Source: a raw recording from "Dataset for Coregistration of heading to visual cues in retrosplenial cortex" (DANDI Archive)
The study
Awake mice are head-fixed under a two-photon microscope inside an air-floated circular chamber with visual cues on its wall. A motor turns the chamber and the mouse walks along with the floor, so its heading relative to the cues changed while its head stays still. The authors image calcium activity in retrosplenial cortex to study how heading and visual landmarks are related there.

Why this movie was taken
It is one recording of many, from a session in which wall cues were swapped between recordings; which cues were up, and whether the lights were on, is not recorded for this clip. Female mouse SKKS089, Slc17a7-Cre; TITL-GCaMP6s: excitatory cell bodies and neuropil express GCaMP6s, which brightens when a neuron fires. One fluorescence panel, 2.18 µm per pixel (about 830 µm across), 920 nm excitation. 180 frames over 53.7 s, about 0.3 s apart, each averaging 3 raw frames, with 2x2 binning and light smoothing, so fast transients are blurred. Fixed contrast; no motion or bleaching correction. It is an excerpt (raw frames 3708-4247 of 7550). Chamber still 0.0-3.8 s, turning 3.9-53.7 s at about 19 degrees/s; full turns completed at 22.8 and 41.8 s.

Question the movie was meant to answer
Does fluorescence of retrosplenial neurons vary with chamber rotation or the mouse's heading, and if so, where and when?

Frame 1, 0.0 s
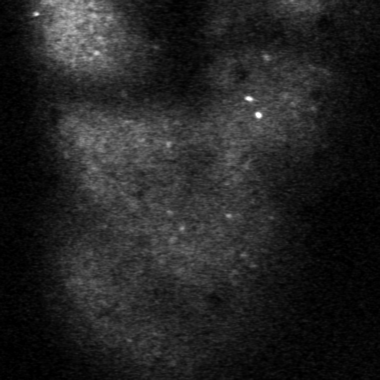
Retrosplenial cortex combines what the animal sees with an internal sense of direction. Its excitatory neurons receive visual input and, through the anterior thalamus, head-direction signals, and in other work some fire only at particular headings or landmarks. Here those neurons carry GCaMP6s. Spikes open calcium channels, calcium binds the sensor, and a cell body brightens over a few hundred milliseconds and dims over a second or more, while the neuropil reports pooled activity in dendrites and axons. Because the head is fixed, turning the chamber will change visual scene and walking without rotating the vestibular organs. Activity that recurs at the same heading on successive turns would suggest tuning; activity that simply rises with turning would fit locomotion, arousal or visual motion.

The chamber is still now, and the population looks mostly quiet: diffuse neuropil fluorescence dominates, with only a few soma-sized spots above it. Two compact cells near each other are far brighter; they may be firing or may simply hold high resting fluorescence, which one frame cannot decide. The dark bands and patches probably lie beneath blood vessels that absorb light, so the brighter patch beyond the broadest band need not be more active tissue.

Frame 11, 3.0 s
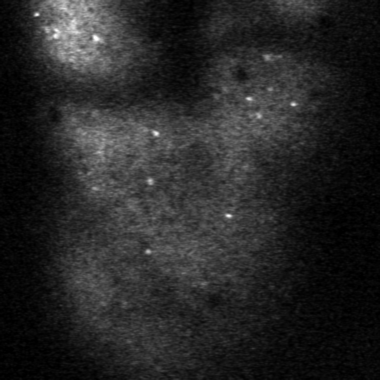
Different retrosplenial neurons are taking over the activity while the chamber, and so the mouse's heading, stays put. The two brightest cells keep their glow for about a second and then dim by 3.0 s, one to less than half and the other to roughly two thirds, which answers the earlier question: they had been firing, and their calcium is now being pumped out faster than spikes replace it. Meanwhile other cells switch on at staggered times. One near that pair builds up from about 0.6 s, and from roughly 1.5 to 2.4 s several more brighten in the central cortex and in the patch beyond the broad vessel. They are scattered rather than clustered, and their separate timing while the tissue moves by about 1 µm or less argues against a focus shift. The neuropil rises by less than a tenth, so this is sparse firing rather than a population-wide surge.

Rotation cannot be the cause. Eye movements, small body movements, arousal or internally generated activity are possible drivers, and none is measured here. Later transients must be judged against this turnover.

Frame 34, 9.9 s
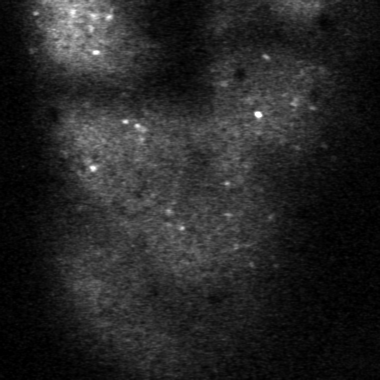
The chamber has been turning since 3.9 s, and the active set of neurons is replaced cell by cell rather than by a population-wide surge. At 4.2 s, mostly the same cells still glow. By 6.6 s, several of these have faded, and one neuron in the cortex across the central dark band has become intensely bright. It is one of the two cells that were bright at the start, so it also fired with the chamber at rest. It stays intense through 9.9 s, while the heading changes by roughly 65°. That outlasts a single GCaMP6s transient, so it is probably still firing. A central cell rises by 5.4 s and then wanes as a close neighbour strengthens; other neurons join by 7.5 s, including one beyond the broad vessel.

The neuropil gains only about 5%, which argues against a strong arousal or locomotion effect. Successive heading preferences could produce this handover, but so could the turnover seen at rest. Several faint cells also appear at 6.6 s, when the tissue jumps by about 4 µm, almost 3 s after turning began; a slight focus change could contribute to those. Heading tuning predicts that the sustained neuron will return around 25.5–29 s.

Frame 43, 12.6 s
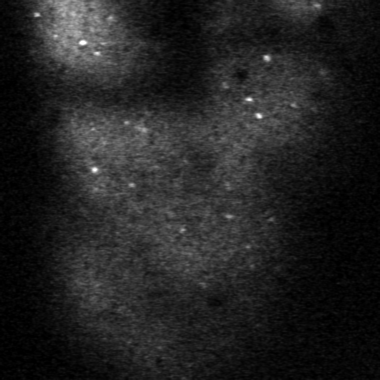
The handover between neurons continues, and it includes close neighbours that switch on at very different times. The neuron across the central dark band that lit up by 6.6 s is still bright, though less so by 12.6 s, and a second cell about 40 µm away joins it from 10.8 s and is strong by 11.4 s. These are the two cells that shone together at the start. Beyond the broad vessel another neuron turns on by 11.7 s as its bright neighbour wanes, and the two cells near the vessel's edge in the central cortex fade gradually. This opposite timing within single patches argues against focus as the cause and suggests that nearby cells receive different input.

The first neuron has now spanned about 115° of heading, so its earlier return window should extend to about 31.5 s. That breadth fits broad tuning, but also persistent firing unrelated to heading, as does the cell near the lateral edge of the central cortex that stays bright throughout. If heading drives the newcomers, they should return near 30 s. The neuropil falls by about a tenth as the tissue drifts back by roughly 3 µm, so general activity is not climbing with continued turning.

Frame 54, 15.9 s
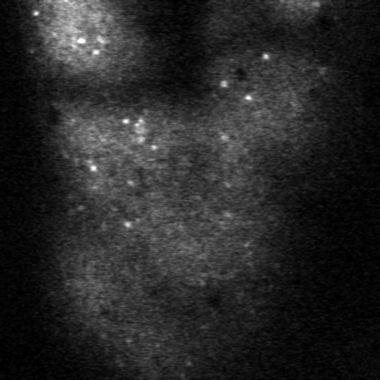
The population moves from cell-by-cell handover to a more coordinated recruitment. From 13.2 s, a neuron near the broad vessel's edge in the central cortex brightens, and close neighbours join by 13.8 s, forming a small cluster that stays active. Across the central dark band, one of the bright pair falls to less than half by 14.4 s and nears background by 15.6 s as its calcium clears, while the other only dims. Opposite changes before any obvious tissue shift point to separate inputs.

Between 15.3 and 15.9 s, cells in all three patches brighten together, including the dimmed member of that pair, and the neuropil rises by about 15–20% in every patch. A shared input, such as a visual landmark or a change in arousal or gait, could do this. However, the tissue also shifts by about 3 µm, so a small focus change may contribute; whether the cells stay bright should help decide.

If heading drives them, the cluster should return from about 32 s and the wider group near 35 s.

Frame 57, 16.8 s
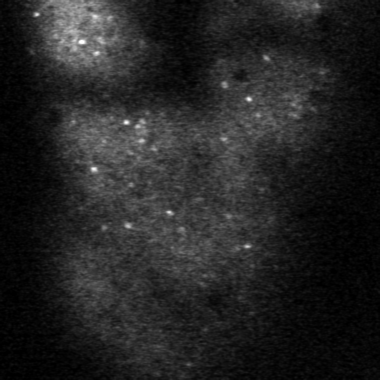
The brief joint recruitment breaks up, and firing passes to another set of neurons farther from the broad vessel. In that deeper part of the central cortex one cell switches on by 16.2 s, and a second becomes clear by 16.5 s and is brighter at 16.8 s, with two faint neighbours. Meanwhile the cluster near the vessel dims and the cell beside it fades. Across the central dark band, two of three bright neurons weaken while the third holds, as does the long-active cell at the lateral edge.

The neuropil loses nearly all of its rise by 16.8 s, so whatever drove the joint event lasted only about a second. The tissue shifts again by about 2 µm from 16.5 s, so focus could explain some dimming and the faintest cells. The first newcomer, however, rose before that shift and is probably firing.

Heading has advanced only about 17°, so this handover is rapid for broad tuning. If heading drives the newcomers, they should return around 35–36 s.

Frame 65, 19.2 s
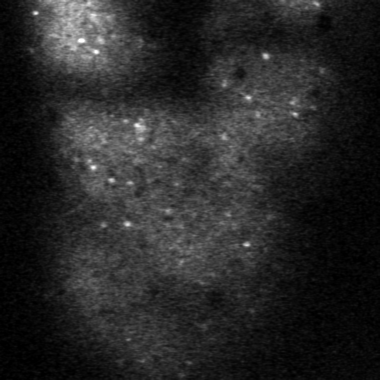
Most of the active neurons first quieten, and then part of the population brightens together as the heading advances about 46°. One of the two deeper neurons that had just switched on fades through 18.3 s and stays dim, as calcium clearance after a short burst would produce, while the other dims and then recovers. By 18.9 s the cluster near the broad vessel strengthens, a new cell appears near the long-active lateral one, and cells across the dark band and beyond the vessel recover, with a neuropil rise of nearly 20% in every patch.

This second joint rise again comes with a tissue shift, here about 5 µm, and small dark vessel-like spots sharpen too. Focus is therefore probably part of it, and the 15.9 s rise deserves the same caution. The animal's movement could cause both the shift and real arousal- or gait-related firing. Focus does not explain everything: the neuron beside the cluster keeps fading as the cluster brightens. Heading tuning predicts that the cluster and the new cell return near 38 s.

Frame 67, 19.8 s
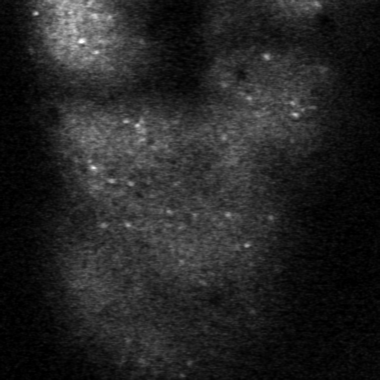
The second joint rise is already collapsing, so whatever produced it was as brief as the first. By 19.8 s the cluster near the broad vessel has weakened, as have several scattered neurons in the central cortex, one across the dark band and one beyond the vessel, and the neuropil has lost most of its gain. Some of these cells lose much of their brightness within 0.3–0.6 s, which is fast for GCaMP6s clearance alone. The tissue also moves by 1–2 µm, so some of the loss is probably defocus.

Not every cell follows. In the deeper central cortex a faint neuron becomes distinct at 19.8 s, and a small cell right beside the fading cluster strengthens, while one across the dark band holds or slightly gains. These opposite changes suggest separate firing, though a single frame cannot secure it. Heading has advanced only about 11°, too little to test tuning; if heading drives the newcomers, they should return near 39 s.

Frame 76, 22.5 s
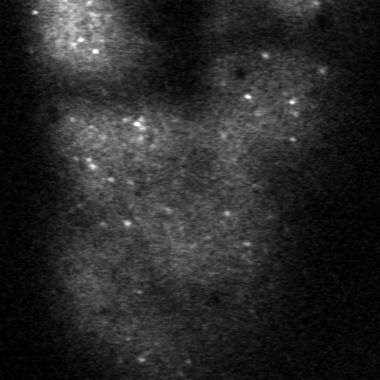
Firing passes through the population one neuron at a time, and then a third broad rise is added on top. The main cell of the cluster near the broad vessel is bright again by 20.4 s and stays so, so its dip at 19.8 s was not the end of its activity. Across the dark band one neuron peaks at 20.4 s and then wanes. In the deeper central cortex one cell jumps up by 21.6 s and is fading as a second, on the more lateral side, peaks from 22.2 s. This order within one region points to separate spike bursts.

By 22.2–22.5 s another neuron across the dark band is strongly active, and cells beyond the vessel, beside the lateral cell and at the deepest edge brighten, while neuropil gains about 20% over 21.9 s. The tissue has shifted about 4 µm, so focus may again contribute, but a third pairing of neuropil rise and shift also fits bouts of movement that recruit the network.

The first turn is almost complete, so repeats can soon be tested. If heading drives them, the deeper pair should return near 40.5–41.5 s.

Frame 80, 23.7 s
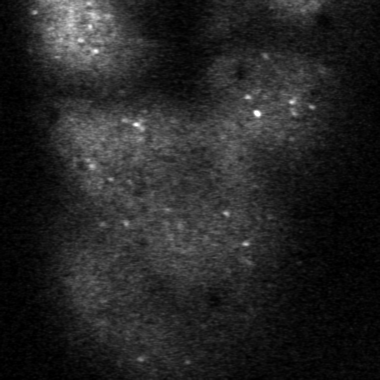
The third broad rise subsides as the second turn begins, while one neuron across the central dark band fires intensely. That cell is modest at 22.8 s, strong by 23.1 s and close to its maximum by 23.4 s, so calcium probably climbs with a burst of spikes. Its neighbour about 40 µm away dims partly at the same time, and a small cell further from the dark band appears by 23.4–23.7 s. A tissue shift of only about 2–3 µm cannot readily explain such opposite changes.

In the central cortex the lateral cell and the deeper, more lateral neuron fade as calcium clears. The cluster's main cell holds, and another deep neuron stays bright. The neuropil loses most of its rise by 23.7 s.

The heading now matches that at about 4.2–4.8 s. The new burst comes from the same position as the neuron seen at 6.6 s, so that cell has probably returned, about 2 s early for a fixed heading.

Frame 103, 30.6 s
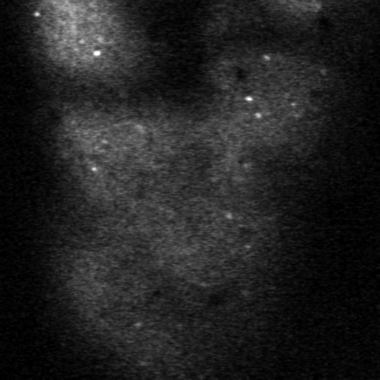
Two neurons across the central dark band change places in brightness, giving the first hint that heading matters. The intense neuron stays near the display ceiling through 28.2 s, too long for one calcium transient, so it is probably still firing. It then dims by 29.4 s and more by 30.6 s, while its neighbour about 40 µm away becomes the brighter cell. Both lie at the positions of the earlier pair, and the intense cell was on for about 8 s on each turn, so its two windows share most of their headings, the second about 2–3 s early. The neighbour's peak near 30 s also falls where predicted. However, it had been moderately active since 22.2 s, alongside the intense cell, so this is a change of balance rather than a clean handover. Tuning may be broad, variable or mixed with other drives.

The cluster beside the broad vessel fades gradually, and several deeper cells go quiet. Beyond the vessel two neurons brighten late as others wane. Neuropil falls by about a tenth, which argues against sustained turning or walking raising activity generally. One repeat still cannot exclude coincidence; the pair should hand over again near 48–50 s, and the cluster should return from about 32 s.

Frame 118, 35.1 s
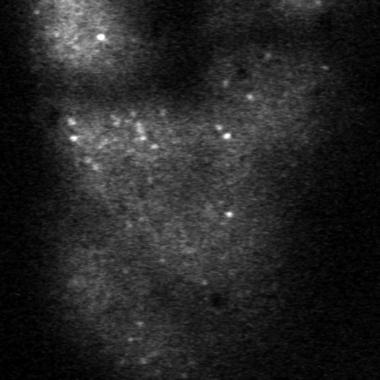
The central cortex recruits many neurons together, but this is only partly the group that was active at the same heading one turn earlier. The cluster beside the broad vessel flickers faintly from 31.2 s, then strengthens from 34.2 s with many neighbours. Two neurons at the central dark band's edge emerge from 33.6 s, and one is intense by 35.1 s; two strong cells at the lateral edge are also new. A wide recruitment therefore comes on schedule near 35 s, yet about half of its cells were not active near 16 s, so it is weak support for a heading-locked ensemble.

Beyond the vessel, one neuron switches on by 31.2 s and stays intense as its neighbour fades. It is not the cell that took over there at 11.7 s, which stays dim, so the handover is not repeated. A deep neuron builds steadily to 33 s and persists, while the second cell across the dark band wanes. Several neurons that had glowed almost continuously, across the dark band and beyond the vessel, fade from about 33.6 s.

Tissue shifts by about 3 µm and dark vessel spots sharpen by 35.1 s. Movement or gait could therefore cause both focus changes and real firing.

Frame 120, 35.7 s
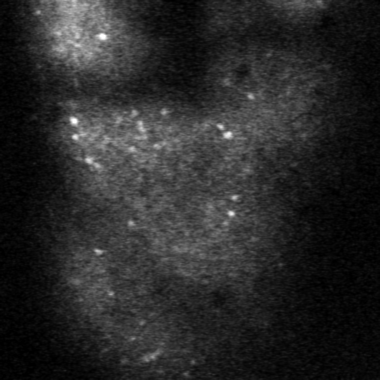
Firing passes to other neurons as the tissue makes its largest excursion so far, and part of the fast flicker is motion. At 35.4 s the intense neuron beyond the broad vessel and the pair at the central cortex's lateral edge dim, then recover by 35.7 s. GCaMP6s is too slow for that dip and rebound, so the tissue shift of 5–6 µm must carry a brief focus change. This further weakens the joint rise at 35.1 s as evidence of shared input.

Two newcomers outlast the excursion: one beside the persistent deep neuron, and one in the deep, more lateral cortex. Both emerge by 35.4–35.7 s, consistent with spiking or with a new focal plane, while the cluster near the vessel dims. Neither position was active at 16.2–16.8 s, the same heading, so they are not the cells predicted to return. The long-steady neurons across the dark band and beyond the vessel are now almost lost. The neuron at the central dark band's edge stays bright throughout, and neuropil begins to climb at 35.7 s.

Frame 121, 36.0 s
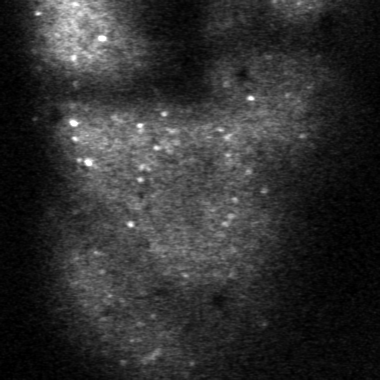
The cortex enters its strongest joint event so far: neuropil rises in every patch, by about 35–45% over its level a second earlier, and many neurons brighten together in the central cortex, at its lateral edge and beyond the broad vessel. The intense neuron at the central dark band's edge, its neighbour, the persistent deep neuron and both newcomers lose brightness in the same 0.3 s. GCaMP6s rarely clears that fast, and the tissue also shifts about 4 µm as dark vessel-like spots sharpen, so some cell bodies have probably moved out of focus and others in.

Focus alone does not readily explain everything. The neuropil peak comes about 0.6 s after the largest tissue excursion, when most of that displacement has reversed, and it is two to three times the earlier joint rises. A sudden body movement or startle, with arousal-related input, could both push the brain and excite the network, but neither is measured. The neuron across the dark band also brightens; persistence after the tissue settles would better support real activity. Heading tuning cannot be read from this step.

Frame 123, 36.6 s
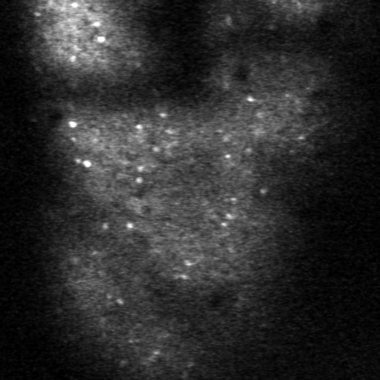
The joint activation persists rather than reversing: neuropil is still about a third above its earlier level at 36.6 s, and several neurons recruited at 36.0 s, in the lateral and central cortex, hold or gain brightness. Sustained glow after the tissue has nearly stopped moving fits real spiking better than a flicker of focus. Some cells do drop: one at the lateral edge loses almost half its brightness by 36.3 s, faster than GCaMP6s usually clears, so a residual change of plane remains likely. The tissue settles slightly offset, and its fine texture has not returned to that seen before the excursion, so part of the new set may simply be a different layer of cells.

Other neurons build up over both steps. Beyond the vessel one emerges by 36.3 s and strengthens while its bright neighbour holds, a deep lateral neuron rises steadily, and the persistent deep neuron recovers. Another deep cell appears by 36.6 s. Several of the brightest cells are clipped, which could hide modest changes. Heading advanced only about 11°, so tuning is not tested.

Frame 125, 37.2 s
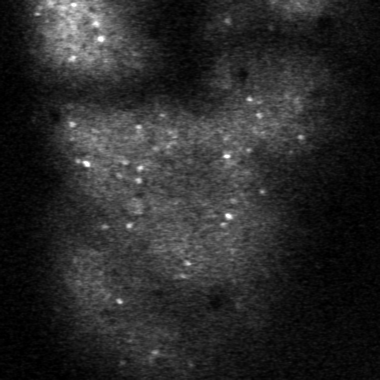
Neurons recruited in the joint event keep firing selectively while neuropil declines, so population drive is fading faster than the activity of individual cells. In the deeper central cortex, one of two close neurons brightens strongly, while its neighbour about 20 µm away weakens slightly. Another neuron, nearer the vessel, also builds, and a deep lateral cell strengthens. Rises over successive frames fit calcium accumulating during spike bursts better than flicker does. Beyond the vessel the newcomer and its bright neighbour both hold, which supports sustained firing there.

Other cells lose signal: the two at the central dark band's edge, intense at 35.7 s, are now weak, while the brightest cell at the lateral edge stays near the ceiling. The tissue moves by less than 1 µm over these frames, so these opposite changes mostly reflect the cells. Neuropil falls from about a third to a fifth above its earlier level, a pace compatible with calcium clearing after a brief shared burst. The same heading at about 18 s also followed a dimming, but 11° of turning is too little to establish tuning.

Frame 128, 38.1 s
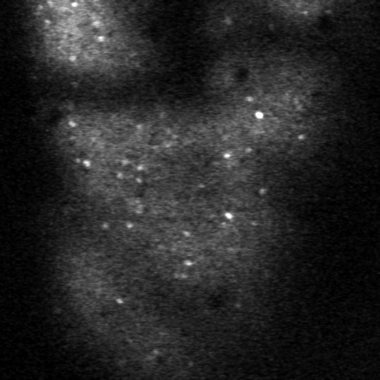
One neuron across the central dark band starts an intense burst while much of the active population winds down. It is modest at 37.2 s, strong by 37.5 s and near the display ceiling by 37.8 s, and it stays there at 38.1 s, so calcium is probably accumulating faster than it clears. Its neighbour about 40 µm away dims, and the tissue barely moves, which argues against focus.

Position and spacing identify this as the intense cell of the earlier pair. It is therefore firing outside its previous heading windows, about 5 s before the return predicted for 42–43 s, which weakens strict heading tuning and favours broad tuning or another drive.

Beyond the broad vessel, several bright neurons fade, as do cells near its edge. The cluster due back near 38 s has not strengthened, but many earlier cells vanished together at the tissue excursion of 35.4 s, so its absence is hard to interpret. A small deep neuron emerges by 37.8 s and persists. Neuropil keeps falling, so this burst is selective rather than part of a general rise.

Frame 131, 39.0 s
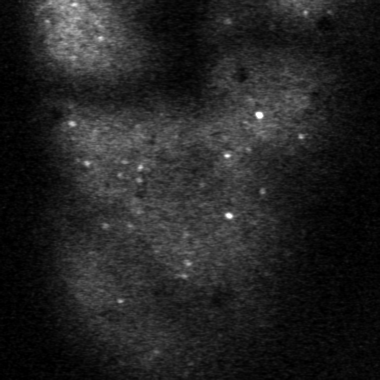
The population activity of the joint event dies away, leaving a few strongly firing neurons. The intense cell across the central dark band stays at the display ceiling, so its burst has probably continued for more than a second. Its neighbour about 40 µm away sinks almost to background. In the central cortex, a cell at the lateral edge and several deeper ones dim, mostly over successive steps, and neuropil returns to its level before 35 s. That pace fits calcium clearing after spiking slows. One deep neuron stays intense and another near the dark band holds, while beyond the broad vessel two cells largely disappear.

The tissue hardly moves, so this decline is mostly the cells' own. It stays slightly offset from its position before 35 s, and most neurons active then are no longer seen.

The chamber is still turning, so rotation alone does not sustain general activity. No clear newcomer marks the return predicted near 39 s, and the vessel-side cluster has not recovered. Because focus may have settled on partly different cells, these absences are weak evidence against tuning.

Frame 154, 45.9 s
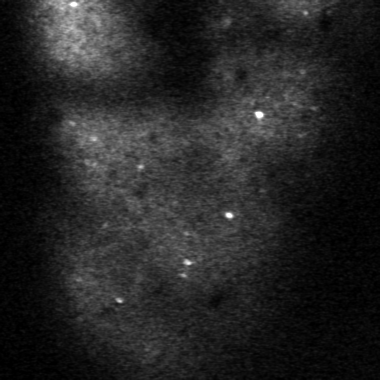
Retrosplenial activity narrows to a few persistent neurons while most others run down, although the chamber keeps turning. The intense cell across the central dark band stays at the display ceiling through about 130° of rotation, so its firing has probably been sustained; clipping would hide any modulation. The intense deep neuron also persists. A cell between these two dims from 40.2 s and is almost at background by 43.5 s, while several vessel-side cells sink too. These gradual losses with little tissue shift fit calcium clearing as spiking slows.

Two cells run against this trend: one in the lateral central cortex becomes clear by 44.7 s, and a deep one brightens by 43.5 s, then fades by 45.9 s.

The cluster, due at about 39.4 s, shows only a weak flicker there. Of the deeper pair due at 40.5–41.5 s, one member is the persistent deep neuron, on at every heading here, and the other does not return; the changed field since 35 s makes that absence weak evidence. The intense cell is active at its predicted heading, but it switched on at about 6.6, 23.1 and 37.5 s, progressively earlier on each turn. That favours slow internal dynamics or drifting tuning over a fixed heading preference; its handover near 48–50 s remains the test. Neuropil shows no rise.

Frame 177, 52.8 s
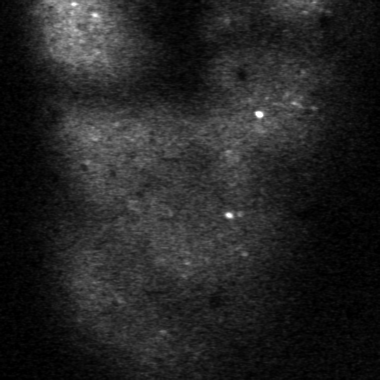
The across-band pair fails its heading test, and the other switches do not repeat earlier ones. The intense cell stays at the display ceiling through 52.8 s, past its handover window, so its firing probably follows slow internal dynamics or has lost tuning. Its former partner, 40 µm away, stays dark. A third neuron in the patch, about 80 µm from the intense cell, switches on at 48.0–48.3 s and fades by 51.6 s, as calcium would after a limited burst. That position was also bright from 0.6 to 7 s and again near 20–26 s, at quite different headings, so this cell is not tuned to one direction.

Beyond the broad vessel, a neuron lights up from about 51 s and holds while a bright neighbour near the field's edge declines slightly. Neither is among the cells that changed places there near 11.7 and 31.2 s, which lie roughly 50 µm or more away, so this is not a heading-locked return.

Elsewhere, two deep cells run down from 47.1 s, and the vessel-side cluster shows no sustained return. Faint cells beside and below the persistent deep neuron at 52.8 s appear as dark vessel-like spots sharpen, so they may reflect focus. Neuropil stays steady.

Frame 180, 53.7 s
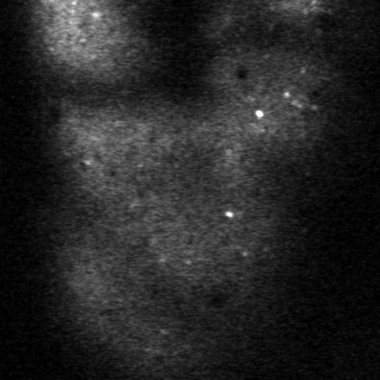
The wide recruitment seen near 15.9 and 35.1 s does not appear on the third turn, although the heading now matches. Only single neurons change. Across the central dark band one cell is distinct only at 53.7 s, about 75 µm from the intense neuron, so a spike burst and a focus change cannot be separated. At the edge of the central cortex, a cell beside a small dark vessel-like spot brightens over successive steps, which better fits calcium building up. The persistent deep neuron stays intense as its faint companion fades, and beyond the broad vessel one bright cell wanes, though motion at the field's edge may contribute. Neuropil stays flat.

The vessel-side cluster is absent too. The earlier joint rises came with tissue shifts and neuropil surges, so motion, gait or arousal explains them better than a fixed heading response. The comparison is not clean, because most of the cells seen before 35 s have not been visible since the large tissue excursion then. Overall, sparse, slowly changing firing dominates during rotation, and about two and a half turns, split by a lasting change in the visible cells, cannot establish tuning.

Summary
Retrosplenial cortex combines visual landmarks with direction signals, and its excitatory neurons here report spiking through GCaMP6s. With the chamber still (0–3.8 s), activity was already sparse and changing: two neurons about 40 µm apart across the central dark band were bright at 0.0 s and dimmed by 3.0 s as others switched on. Turning from 3.9 s produced no lasting rise in neuropil or population activity. Instead, firing passed between neurons, often with seconds between neighbours. Brief joint rises near 16, 19 and 22.5 s raised neuropil by about 20% in every patch, each with a tissue shift of 3–5 µm.

The main event came at 35–39 s. The tissue lurched by more than 5 µm at 35.4 s, neuropil surged by about 35–45% at 36.0 s and decayed by 39 s, and many neurons lit up. Most neurons that had been active for the first 35 s were lost then and were not seen again, while a different set persisted. The activity then ran down, leaving one neuron across the dark band and one deep neuron dominant although turning continued.

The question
The movie answers it partly. Fluorescence does not simply follow rotation: neurons fire at rest, and most quieten during continued turning (38.1–45.9 s). It does vary with brief events that accompany brain movement, probably gait or arousal.

Heading tuning is not established. The best hint is the across-band neuron, on for about 8 s at largely overlapping headings on the first two turns. But it came on earlier each turn (about 6.6, 23.1 and 37.5 s), fired at rest, and then stayed on to the end. The switches beyond the broad vessel near 11.7, 31.2 and 51.6 s involve different cells, and a neuron that returned at 48 s had fired at other headings. Across the population, matching the second turn to the first by heading gave no better agreement than mismatched headings. Few cells need be tuned: in freely moving mice about 12% of retrosplenial units met a head-direction criterion [PMC10932540]. After 35 s the visible cells were largely different, so absences on the third turn are weak evidence. Unknown cues and lighting leave landmark effects undetermined.

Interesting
The set of visible neurons was replaced at about 35–36 s. Positions of active cells overlapped by roughly half or more between most earlier periods but by only about 10–40% across this moment; in another recording of this mouse overlap stayed at about one half to four fifths throughout. A body movement may have left the imaging plane slightly displaced, and may also have switched the network state. Fine tissue texture changed lastingly, which supports a focal shift, but several cells stayed in place and neuropil surged and decayed, which supports real firing too. I am confident of the replacement, unsure of the mix. A calcium-insensitive label, volumetric imaging and tracking of pupil and gait would separate them.

One neuron across the dark band stayed at the display ceiling from 37.8 to 53.7 s, through most of a turn. It could reflect persistent network firing, a drifting preference or unhealthy calcium handling; its earlier on-off cycles make the last less likely. Clipping hides any modulation. Electrical recording, or following the cell over many turns and at rest, would decide.

That neuron and its neighbour 40 µm away were bright together at rest and, at unequal levels, from 23 to 30 s, yet each was also active without the other. They may share one input and differ in another. My confidence is low to moderate. Motion-corrected traces over many turns could test this.

